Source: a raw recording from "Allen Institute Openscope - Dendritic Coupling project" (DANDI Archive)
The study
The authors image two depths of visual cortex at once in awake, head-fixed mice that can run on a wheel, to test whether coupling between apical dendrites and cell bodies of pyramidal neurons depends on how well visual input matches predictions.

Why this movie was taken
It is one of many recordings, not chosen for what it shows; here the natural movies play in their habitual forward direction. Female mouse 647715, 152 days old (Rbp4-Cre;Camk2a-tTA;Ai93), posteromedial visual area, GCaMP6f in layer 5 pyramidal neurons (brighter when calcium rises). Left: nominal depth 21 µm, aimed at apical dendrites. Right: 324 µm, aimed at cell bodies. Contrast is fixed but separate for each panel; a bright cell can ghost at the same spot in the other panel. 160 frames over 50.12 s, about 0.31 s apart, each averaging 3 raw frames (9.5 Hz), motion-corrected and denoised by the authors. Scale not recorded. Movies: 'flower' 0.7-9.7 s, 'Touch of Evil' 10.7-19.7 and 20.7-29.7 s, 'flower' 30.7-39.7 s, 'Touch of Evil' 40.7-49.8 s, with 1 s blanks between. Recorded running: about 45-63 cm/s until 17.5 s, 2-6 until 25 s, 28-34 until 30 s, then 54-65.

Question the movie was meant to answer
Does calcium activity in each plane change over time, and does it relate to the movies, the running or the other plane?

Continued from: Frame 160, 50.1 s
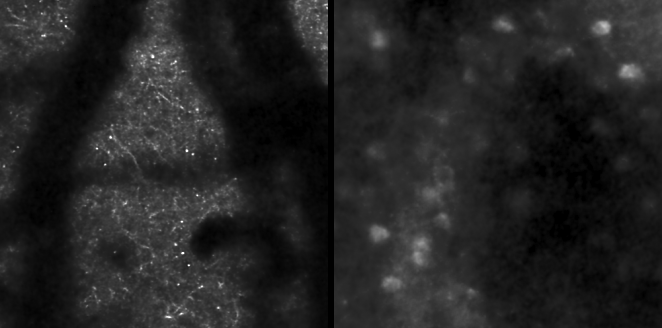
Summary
Layer 5 pyramidal neurons integrate input at their cell bodies and in tufts beneath the pia. Spikes backpropagating up the trunk or calcium spikes starting in the tuft can link the two. Here, small changing sets of somata and tuft branches were active, never the whole population. Individual somata rose within a few tenths of a second and faded over a second or more, consistent with bursts followed by calcium clearance. After both 'flower' showings, a compact cluster neuron surged (10.1, 40.0 s). It then fired 0.4-0.7 s into all three 'Touch of Evil' showings. A neuron with a visible process followed, flaring 2.9-3.2 s in (13.9, 23.6, 43.8 s). Tuft branches usually flared and faded faster than somata, and the same sets returned with the same soma: one soma beyond the dark region had its branches light up in all six of its large bursts (2.8, 6.3, 14.5, 31.2, 34.7, 39.1 s). The widest tuft event, at 28.1-28.4 s, joined at least two such sets. Firing continued when running slowed between 17.5 and 25 s. By 50.1 s, both planes again resembled the 0.0 s baseline.

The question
Yes for change over time, and largely yes for the other plane. Activity clearly changes in both planes: compare 0.0, 10.1, 28.1 and 34.7 s. At least eight somata rose together with a particular set of branches on two or more occasions, far more tightly than when the same traces are shifted in time. The edge soma and straight branch did so at 4.4, 5.4, 29.9 and 34.7 s. This strongly suggests soma and tuft of single neurons, as in primary visual cortex, where coupling is high but some somatic events fade before the tuft [PMC6974354]. Coupling was not universal: the compact neuron and a soma across the field fired often without a consistent tuft partner, and one branch set flared at 44.4 s without a clear soma. No trunk was traced, so shared input is not excluded. Visual content times some neurons, but modestly: the somatic pattern resembled itself between showings of a clip (correlation 0.1-0.3) and hardly at all between clips. Running does not set the overall pattern: somatic onsets were about as frequent in slow as in fast running, and most frequent at intermediate speed from 25 to 30 s. It may still adjust individual responses.

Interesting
The dendrite-bearing neuron's tuft neurites flared about 3 s into every 'Touch of Evil' (13.9, 23.6, 43.8 s), but little with its other bursts (12.0, 25.5, 41.9 s), although the last was almost as bright in its soma. Burst size may not be enough; feedback reaching the tuft at that moment of the movie may be needed too. Confidence is moderate, because display clipping hides the peaks. Evoking graded bursts with and without that scene would test this.

The compact neuron surged just after 'flower' ended both times, but not after 'Touch of Evil', and fired again early in the next clip. It may respond to that clip's last scenes, or signal a learned transition. The recurrence is fairly convincing, its cause uncertain. Shuffling clip order, lengthening blanks and cutting the final scenes would separate these.

Two somata across the field stay bright throughout while others come and go. Steady firing, high resting calcium or excess GCaMP could explain this. The steadiness is clear, its cause is not. Checking nuclear filling, recording their spikes and comparing a calcium-independent label would help.

